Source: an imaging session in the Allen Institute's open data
# One picture, a moving scene or a blank screen: a division of labour among somatostatin interneurons

Somatostatin (Sst) interneurons are often treated as one source of inhibition, which rises and falls with the summed activity of the surrounding cortex. In the upper visual cortex of this mouse they split at least three ways. Nearly a quarter answered mainly to one of eight familiar pictures, and most of those ignored a natural film. A larger group followed the film vigorously but gave weak, broad responses to the pictures, which grew after the first flash. A few did the opposite of both and became active when the screen was blank. What was on the screen largely decided which Sst cells were at work.

## The circuit and the experiment

Sst cells inhibit the dendrites of pyramidal neurons. They are thought to pool excitation from a wide stretch of cortex and tend to prefer large stimuli (Dipoppa et al., 2018). They inhibit, and are inhibited by, interneurons that express vasoactive intestinal peptide (VIP; Millman et al., 2020).

This Allen Institute session followed calcium signals in 75 Sst cells, 101 to 221 µm deep, in a 138-day-old female mouse. Four areas were imaged together at two depths each: primary visual cortex (V1, 27 cells) and the lateral (LM, 10), anterolateral (AL, 21) and anteromedial (AM, 17) areas. Five further outlines were set aside as probable echoes of a cell in the neighbouring plane. Activity is given as ΔF/F, where 1 means a doubling of resting fluorescence.

For an hour, a natural picture flashed for 0.25 s every 0.75 s. About every ten seconds it changed to another of eight pictures, here called A to H, and the mouse could earn water by licking at the change. She had seen these pictures in 20 earlier sessions. On 207 occasions a flash was omitted. Five minutes of grey screen came before and after the task, followed by ten showings of a 30-second film.

The mouse hardly ran, exceeding 2 cm/s only about 2% of the time. She caught 23 of 81 changes in the first 16.5 minutes and 1 of 258 after that. The session therefore mostly shows the cortex of a still animal that knows the pictures and has stopped answering them.

## Seventeen cells each answer mainly to one picture

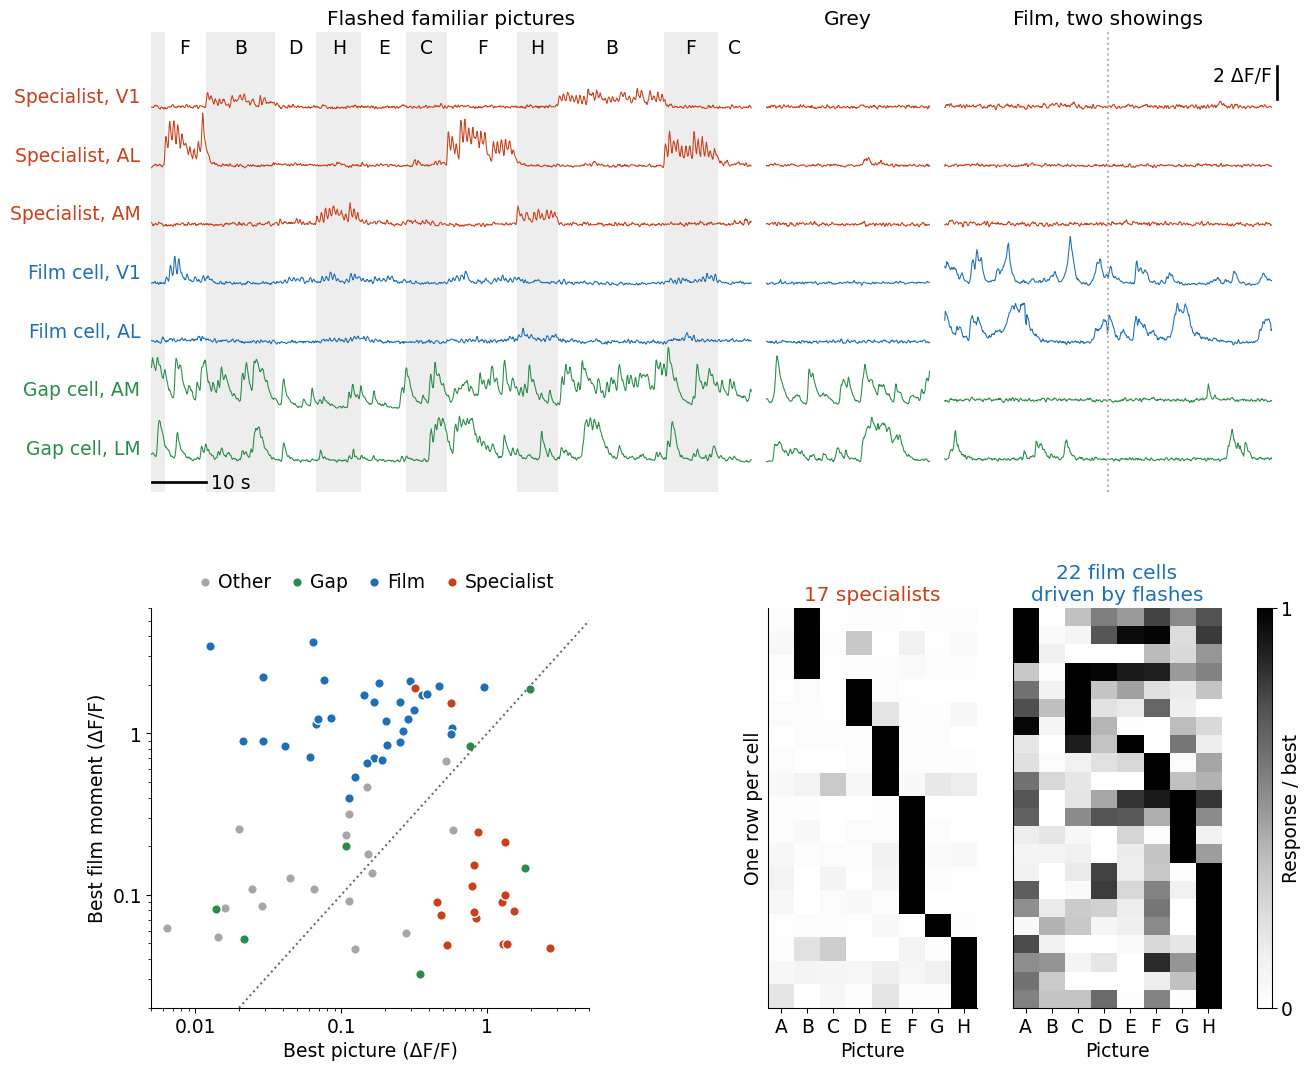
*Top: seven cells during pictures, grey screen and film; letters mark the picture being flashed. Bottom left: each cell's best picture against its best moment of film; for gap cells, the picture value mostly reflects activity carried over from the blank. Bottom right: picture preferences of two groups.*

Seventeen cells (23%) were specialists: their best picture evoked at least 0.3 ΔF/F and at least three times the response to the runner-up. Most cleared that bar easily. The median specialist gave 0.83 ΔF/F to its best picture and 0.09 to the next. On a sparseness scale where 0 means equal responses to all pictures and 1 means a response to only one, it scored 0.95. It reached half its peak 0.14 s after the flash began.

Outside their picture these cells were nearly idle. The typical specialist produced six large calcium transients a minute during the task, each about 1.1 ΔF/F high and 0.4 s wide, and 91% of them fell while its picture was being shown. On the grey screen it produced fewer than one every two minutes.

The preferences were stable. Fourteen cells qualified on the first half of the task alone, and all kept their picture in the second half, by a median margin of 17 to 1. Specialists occurred in all four areas and covered six of the eight pictures. From these 17 cells, the picture on the screen could be identified on 95% of held-out flashes, against a chance level of about 13%.

A cell that summed its neighbours indiscriminately should not be this selective, although calcium signals miss weak firing and can exaggerate selectivity. The specialists probably draw on a small set of similarly tuned excitatory cells, or have a high threshold that only one picture crosses. Training may have helped, since repeated exposure increases Sst responses to a familiar grating in layer 4 of V1 (Hayden et al., 2021). This session has no untrained baseline and no new pictures, so that remains a guess.

## The film recruits different cells

Thirty-five cells followed the film reliably, with a correlation between showings above 0.5. The boundary was clear, as no cell fell between 0.4 and 0.5. Only two of these 35 were specialists. The other 33 (44% of all cells) are called film cells here.

The median film cell reached 1.22 ΔF/F at its best moment of film and only 0.17 for its best picture. Its large transients rose from about two a minute during the task to eight during the film. Eleven film cells barely registered the pictures. The 22 that gave at least 0.1 ΔF/F were broadly tuned, with a sparseness of 0.48. They typically responded detectably to seven of the eight pictures, against three for specialists.

Specialists went the other way. Their median film peak was 0.09 ΔF/F, a tenth of their picture response, and averaged over showings 15 of the 17 peaked at about 0.25 or less. The two exceptions, one in V1 and one in LM, reached 1.9 and 1.5, so the division is strong but not absolute.

The film came last and the pupil was smaller by then, but neither fading cells nor low arousal explains the silence. Specialists still gave 0.71 ΔF/F in the last ten minutes of the task, and 0.74 when the pupil was in its smallest third. The contrast also held with or without subtracting the glow of surrounding tissue.

Film cells behave as the pooling account predicts, responding to many things and most strongly to continuous input. The film differs from the pictures in motion, duration and familiarity, and any of these could matter. A very selective cell might also simply fail to meet its trigger in 30 seconds of footage. The specialists' silence therefore does not prove that they respond only to learned pictures.

## Some specialists depend on where the eye points

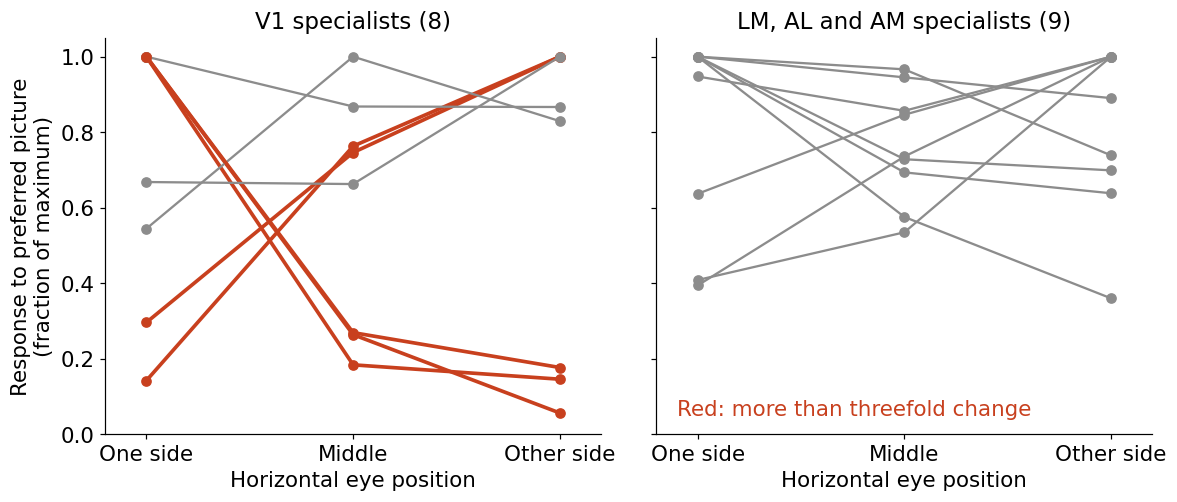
*Each line is one specialist's response to its preferred picture, with flashes divided into thirds by eye position.*

Several V1 specialists responded through one run of their picture and then skipped another entirely. Eye position accounted for much of this. In five of the eight V1 specialists, the response changed 3.4-fold to 18-fold between the two outer thirds of horizontal eye position. Four of these cells shared one imaging plane, and two favoured each side. A general change in arousal would be unlikely to push neighbours in opposite directions.

Eye position predicted a median 26% of the flash-to-flash variance of V1 specialists on held-out runs, beyond what pupil size, movement and elapsed time predicted. For film cells the figure was 3 to 4%.

None of the nine specialists in higher areas changed threefold, which would fit larger receptive fields there. However, three came close, and the variance explained by eye position in higher areas (12%) was not reliably lower than in V1. The difference between areas is only a hint.

The likely mechanism is that these V1 cells respond to a local feature, which the eye carries into and out of a small receptive field. This argues against reading them as detectors of a whole remembered picture. It also suggests that an eye movement can switch a source of inhibition on or off while the screen stays the same.

## Film cells build up after the first flash

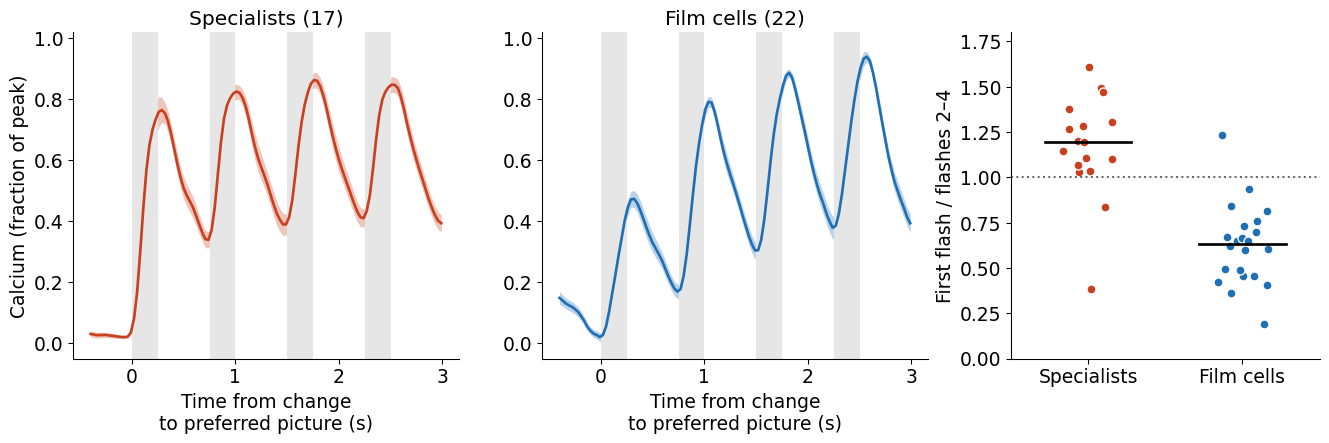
*Left and middle: average responses after a change to each cell's preferred picture; grey bars are flashes. Right: response to the first flash relative to the next three, allowing for leftover calcium. Each dot is a cell.*

Specialists responded at full strength as soon as their picture appeared. After allowing for calcium left over from the previous flash, their first response was a median 1.20 times their response to flashes two to four. Film cells started at only 0.63. Of the 22 film cells driven by flashes, 21 started low, 16 of them significantly, and none started significantly high. Of the 17 specialists, ten started significantly high and one significantly low. Flash order played no part in defining the groups, and the gap remained among cells with responses of similar size, so this is independent evidence that they differ.

The size of the effect depends on how leftover calcium is handled. Across other measures the specialists' ratio ranged from about 0.9 to 1.9 and the film cells' from about 0.5 to 0.8. Measured simply as the rise from just before each flash, the film cells' ratio was not reliably below 1. The gap between the groups held under every measure (p < 0.001). It also held late in the session, with the mouse neither moving nor licking.

The build-up restarted with each new picture. In 11 film cells, enough changes ran between two pictures that both drove the cell. These cells had just been active, yet their first response to the new picture was still only 0.62 of the following ones. A simple warming up of the cell or of the calcium indicator fits that poorly. The boost was also temporary: by flashes nine to twelve, film cells had sagged to 0.73 of their early level, much as specialists did (0.82). Film-cell activity thus crests roughly one to three seconds after a change.

Excitatory synapses onto Sst cells strengthen greatly with rapid repeated use (Pala and Petersen, 2015, in touch cortex). A new picture would engage a fresh set of synapses that have not yet strengthened. Whether that strengthening could bridge half a second of grey is uncertain, and a brief burst of VIP inhibition at the change would look similar. Either way, the first view of a new picture probably meets less of this broad inhibition than the second.

## A few cells fill the gaps

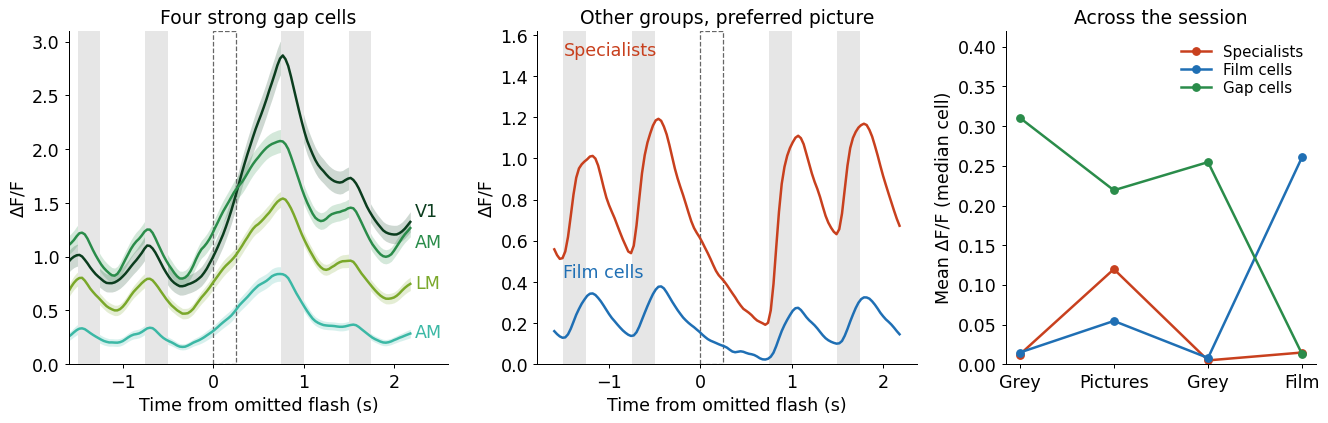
*Left and middle: activity around an omitted flash (dashed box). Right: average activity of each group's median cell in the four parts of the session.*

When a flash was omitted, the calcium signal in specialists and film cells simply decayed. Seven other cells (9%) increased their activity. Three of these gap cells rose only faintly, by less than 0.1 ΔF/F. Four rose strongly: one in V1, one in LM and two in AM.

Each ordinary flash pushed these four down, to a low point about 0.4 s after its onset, and they climbed again during the grey interval. When the next flash failed to come, they kept climbing until the pictures resumed. They peaked at 0.8 to 2.9 ΔF/F, which was 1.5 to 2.8 times their usual peak. The surrounding tissue barely brightened, and the mouse did not start moving. The climb was about as large after she stopped working as before.

This could be mistaken for a signal of violated expectation, but two observations favour something simpler. The rise began before the missing flash was due, and in two of the four cells its slope did not change at that moment, though it steepened in the other two. Gap cells were also active during minutes of plain grey, when no flash was due, typically producing eight to ten large transients a minute.

The flashed pictures barely lowered their average activity, but the film, which has no blanks, suppressed it strongly. The median fell from 0.26 ΔF/F on the preceding grey screen to 0.01, with six of the seven declining, although the strong V1 and LM cells still burst at certain moments. At matched pupil size, three of the four strong cells still fell by 86 to 98%. The LM cell fell by only 30%, so lower arousal may explain much of its drop.

They are probably spontaneously active cells that visual input holds down. Ramps through omissions are also seen in visual cortical spiking, where they appear to continue the recovery from the last picture (Nitzan and Buzsáki, 2025). The surprise is the cell type. In this task, suppression by familiar pictures and ramping through omissions are hallmarks of VIP cells (Garrett et al., 2020), the usual opponents of Sst cells.

The source of the suppression is unknown. The strong V1 gap cell was most active during picture B, the one picture that failed to drive V1 film cells, as if released from their inhibition. Against that idea, stronger film-cell responses on single flashes were not followed by weaker gap-cell activity (correlations of 0.00 to 0.14). All seven gap cells lay in the shallower plane of their area, at 101 to 137 µm, making up 7 of 40 cells there and none of the 35 deeper ones. That hints at a superficial subtype, but the four strong cells alone could have fallen that way by chance.

## Neighbouring film cells act alike, and some cells ignore the stimuli

Reliable film responses were unevenly spread. They occurred in 15 of 21 cells in AL, 6 of 10 in LM, 11 of 27 in V1 and only 3 of 17 in AM. With one imaging site per area, this may reflect the part of the screen each site viewed as much as the area itself.

Film cells in the same area tended to favour the same moments. Their film responses correlated at a median of 0.43, against 0.22 between areas. Within an area, similarity fell from 0.53 for cells less than 100 µm apart to 0.36 beyond 200 µm (p = 0.02 against shuffled positions).

The film cells driven by flashes also fluctuated together across repeats of the same picture. With pupil size, gaze and movement accounted for, these fluctuations correlated at 0.20 within an area and 0.09 between areas, against zero for time-shifted data. They too weakened modestly with distance inside the 400 µm field, but cells more than 200 µm apart remained correlated. This fits cells that draw on overlapping pools of excitatory neurons several hundred micrometres wide.

Eighteen cells belonged to none of the three groups. Two of them preferred particular pictures but peaked about 0.3 s after the picture vanished. Seven (9% of all cells) responded appreciably to nothing shown, staying below 0.05 ΔF/F for every picture and 0.3 for the film. Two of these were no brighter than the surrounding tissue and may not be cells at all. The other five, four of them in AM, produced rare transients above 1.5 ΔF/F, so they were capable of strong activity. Two of the AM cells did so during bouts of fidgeting, with the pupil wide and the eye often far to one side. Arousal or a shifted view may drive those two, and the triggers of the rest are unknown.

## The cells keep reporting pictures after the mouse stops

Sst activity identified the picture on 99% of held-out flashes while the mouse was working and on 98% afterwards. On the very first flash of the 315 changes she missed, it identified the new picture 87% of the time, not reliably less than the 96% for the 24 she caught. Her failure to lick was evidently not a failure of the pictures to reach these cells. Responses of both specialists and film cells did shrink by about a quarter after she stopped, but this cannot be separated from slow drift in the recording.

All three groups were more active when the mouse was aroused. Between the smallest and largest thirds of pupil size, responses grew 1.4-fold in specialists and 1.9-fold in film cells, and gap-cell activity roughly doubled. In the late, motionless, lick-free periods, the median effect was 1.0-fold in specialists, 1.4-fold in film cells and 1.9-fold in gap cells. Cells varied widely within each group, however, and the difference between specialists and film cells was not reliable (p about 0.1). Neuromodulators acting on these cells or on their inputs are the likely cause of the rise. Inhibitory subtypes are known to differ in their sensitivity to brain state according to their gene expression (Bugeon et al., 2022), but this session does not establish such a difference.

## What this suggests

In this one mouse, Sst activity had three separable parts: a prompt and selective response to particular pictures, a broad response that built up over the first flashes and was strongest for the film, and a background that each flash interrupted and the film largely suppressed. An average over all Sst cells would blur them together.

The groups are defined by activity, and they may or may not be molecular types. The mouse line also labels some fast-spiking interneurons, about 3% of labelled cells in upper V1 and 6 to 10% in most other regions examined (Hu et al., 2013). That seems too few to account for the specialists, but it could account for a handful of gap cells. No pyramidal cells were recorded, so the effect of each group on its targets is inferred. The most telling next test would be to follow the same cells through training, and see whether specialists exist from the start or are recruited from the broadly tuned pool.

